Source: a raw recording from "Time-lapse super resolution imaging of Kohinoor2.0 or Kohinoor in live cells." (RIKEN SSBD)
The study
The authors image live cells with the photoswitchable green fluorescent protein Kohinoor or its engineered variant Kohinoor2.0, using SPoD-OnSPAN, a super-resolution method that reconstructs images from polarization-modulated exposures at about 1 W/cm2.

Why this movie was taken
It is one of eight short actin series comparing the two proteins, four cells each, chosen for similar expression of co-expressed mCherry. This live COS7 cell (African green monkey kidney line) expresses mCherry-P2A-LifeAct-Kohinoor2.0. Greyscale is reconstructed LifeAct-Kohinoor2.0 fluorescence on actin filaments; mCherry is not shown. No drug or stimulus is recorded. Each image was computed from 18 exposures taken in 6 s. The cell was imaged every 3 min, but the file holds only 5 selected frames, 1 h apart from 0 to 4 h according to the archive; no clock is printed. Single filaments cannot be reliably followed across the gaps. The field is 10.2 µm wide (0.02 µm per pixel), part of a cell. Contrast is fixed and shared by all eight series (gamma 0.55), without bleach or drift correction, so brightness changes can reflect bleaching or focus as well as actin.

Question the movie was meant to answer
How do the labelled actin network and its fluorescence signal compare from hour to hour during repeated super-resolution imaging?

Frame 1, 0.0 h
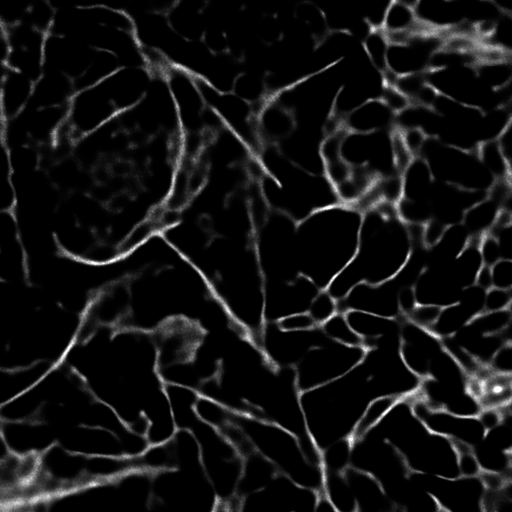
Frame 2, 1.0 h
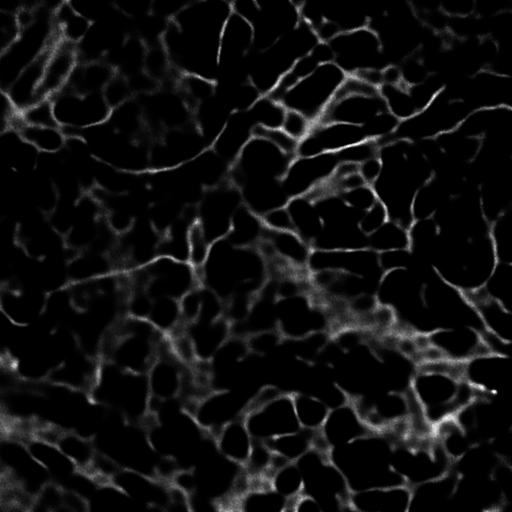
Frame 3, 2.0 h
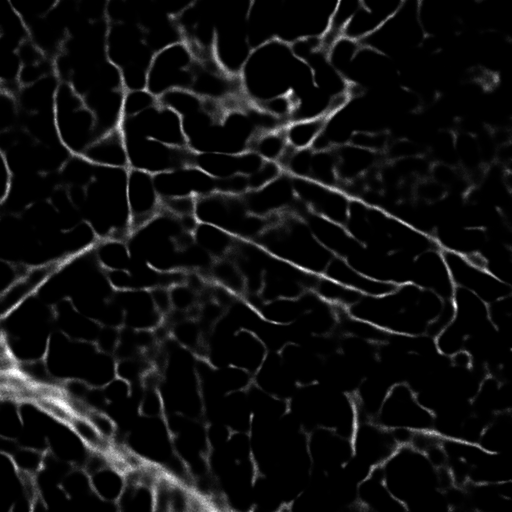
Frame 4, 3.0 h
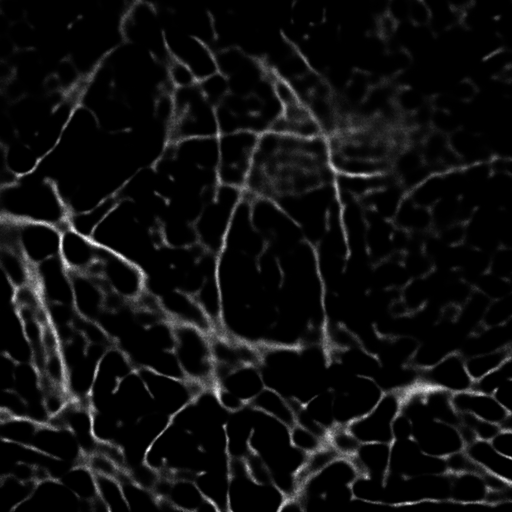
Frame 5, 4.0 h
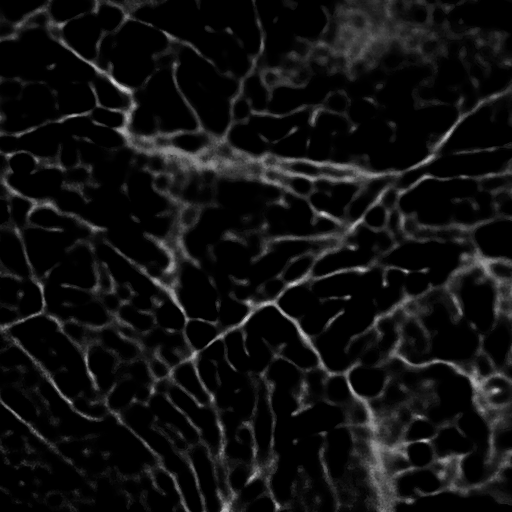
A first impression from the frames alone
An actin core inside an incomplete ring recurs at one site after four hours of network replacement. Seen: a core about 0.15 µm wide within a ring about 0.6 µm across lies at nearly the same field position at 0 and 4 h, and a bright spot lies within 0.1 µm of it at 1 h. Nearly every other strand has changed. Inference: if the structure is cellular, the site hardly drifted, so the loss of layout around it is real remodelling, and a stable membrane or adhesion site may nucleate podosome-like or vesicle-coating actin repeatedly. If it is instrumental (a camera defect turned into spot and halo by reconstruction), its fixed position is explained trivially. The ring's continuity with neighbouring strands favours a cellular structure, but the narrow 1 h spot favours a defect. Either answer affects how the movie is read.

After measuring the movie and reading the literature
Recurring actin dot is probably an imaging artefact
A bright dot, twice with a dark moat and outer ring, sits at one image position in four of five hourly pictures of a cell's actin, but similar fixed dots appear at shared positions in different cells of the same dataset, so it is more likely an imaging artefact than a recurring actin structure.

What could not be tested comes first: no raw exposures, dark frames or 3-min frames were available, and this exact position is not a persistent spot in any of five other cells. The cause is therefore inferred.

LifeAct marks actin in this COS7 cell, and the cortical network looks largely replaced from hour to hour. Near the right margin one place carries a spot in 4 of 5 frames, twice as a core in a nearly closed ring (0 and 4 h). I correct the first reader: a narrow speck is also present at 3 h, and only 2 h is empty. The place is the most persistent in the field for five window sizes, and 0 of 300 shifted nulls equal it. So the recurrence is real in the pixels.

A structure that stays while its surroundings turn over could be a lasting adhesion or membrane site. The other cells argue against reading it that way. Fixed specks occur in 3 of 5 other movies. Three positions are shared between one Kohinoor and one Kohinoor2.0 cell (joint p = 0.00005), and one of these also with a second Kohinoor cell. Different cells cannot share an adhesion site, so these specks belong to the instrument. On bright actin, one shared position carries a wide saturated blob with a dark moat and, in one frame, a full ring, much like 0 h here. At another, strands run into the speck, so continuity with neighbouring strands is no proof of a cellular origin. Instrumental sites also go missing in single frames, as this one does at 2 h.

Averaging 18 exposures and reconstructing them could produce the figure: a generic deconvolution of a small fixed excess gives core, moat and ring, wider on a brighter background. This is not the authors' algorithm.

Evidence against my reading: the spot is absent at 2 h on a dark background; it is brightest where actin is brightest; specks in the Kohinoor cells reach ring coverage of only 0.58; rings surround 46 of 2132 isolated blobs across six movies, so real strands can form one. I give the artefact 82%, coincidence of real actin 13%, and a recurring nucleation site 4%.

The source paper, PMC8350982, used a CMOS camera; the passages read mention neither the structure nor hot-pixel correction. CMOS hot pixels are a known cause of super-resolution artefacts (PMC9188588). What remains is a caution for this dataset: a core-and-ring figure is not evidence of a podosome or coated vesicle, and a fixed position does not show that the cell did not drift.

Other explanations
1. Different actin structures at the same site by coincidence, about 13%. For: shapes differ between frames, 2 h is empty, rings occur around 46 of 2132 isolated blobs in six movies, and ring prominence is matched by 8-15% of strong spots in the same frame. Against: 0 of 300 shifted nulls reach this persistence; best site in the field for all five windows.
2. A stable membrane or adhesion site repeatedly building podosome-like or vesicle-coating actin, about 4%. For: fixed position and core-plus-ring shape. Against: fixed sites of similar form exist at positions shared by different cells; near-resolution-limited specks at 1 and 3 h; no marker, and 1 h sampling shows no nucleation event. Not tested, because no second channel or 3-min frames exist here.
3. An immobile fluorescent particle on the coverslip, about 1%. Against: gone at 2 h.

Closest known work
Nearest, PMC9188588 (opened at passages on hot pixels): CMOS hot pixels have raised offset and noise and cause artefacts in super-resolution images. Same: fixed-position camera defects. Differs: localisation and wide-field imaging, not SPoD-OnSPAN. What is left is only a local caution for this dataset.
PMC8350982 (opened): source paper, same data, not discussed in the passages read.
PMC5708734 (opened at passages): small LifeAct cortical clusters that move and are tracked for tens of seconds; differs from a fixed site over hours.
PMC6858452 and PMC3921150 (not opened, abstracts): podosome actin core with adhesion-protein ring.
PMC5316839 (not opened, abstract): actin vortices, stars and asters in HeLa cells.

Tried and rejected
Position (495,390) in five other cells: not persistent in any. Partner spot 258 rows away, suggested by a pair of specks in each Kohinoor cell: absent. Ring prominence as a diagnostic: 3.5-6.4 against medians of 1.2-1.5, but matched by 8-15% of strong spots, so rejected as decisive. Equal wander of specks as a diagnostic: rejected because the search window imposes it. Persistence in Kohinoor2.0 cell 1 does not pass the single-site threshold; only the joint test of three positions does. My earlier statement that three specks of other movies have rings is withdrawn: partial arcs at most in the Kohinoor cells, one full ring in Kohinoor2.0 cell 1. The first detector script failed and was rewritten.

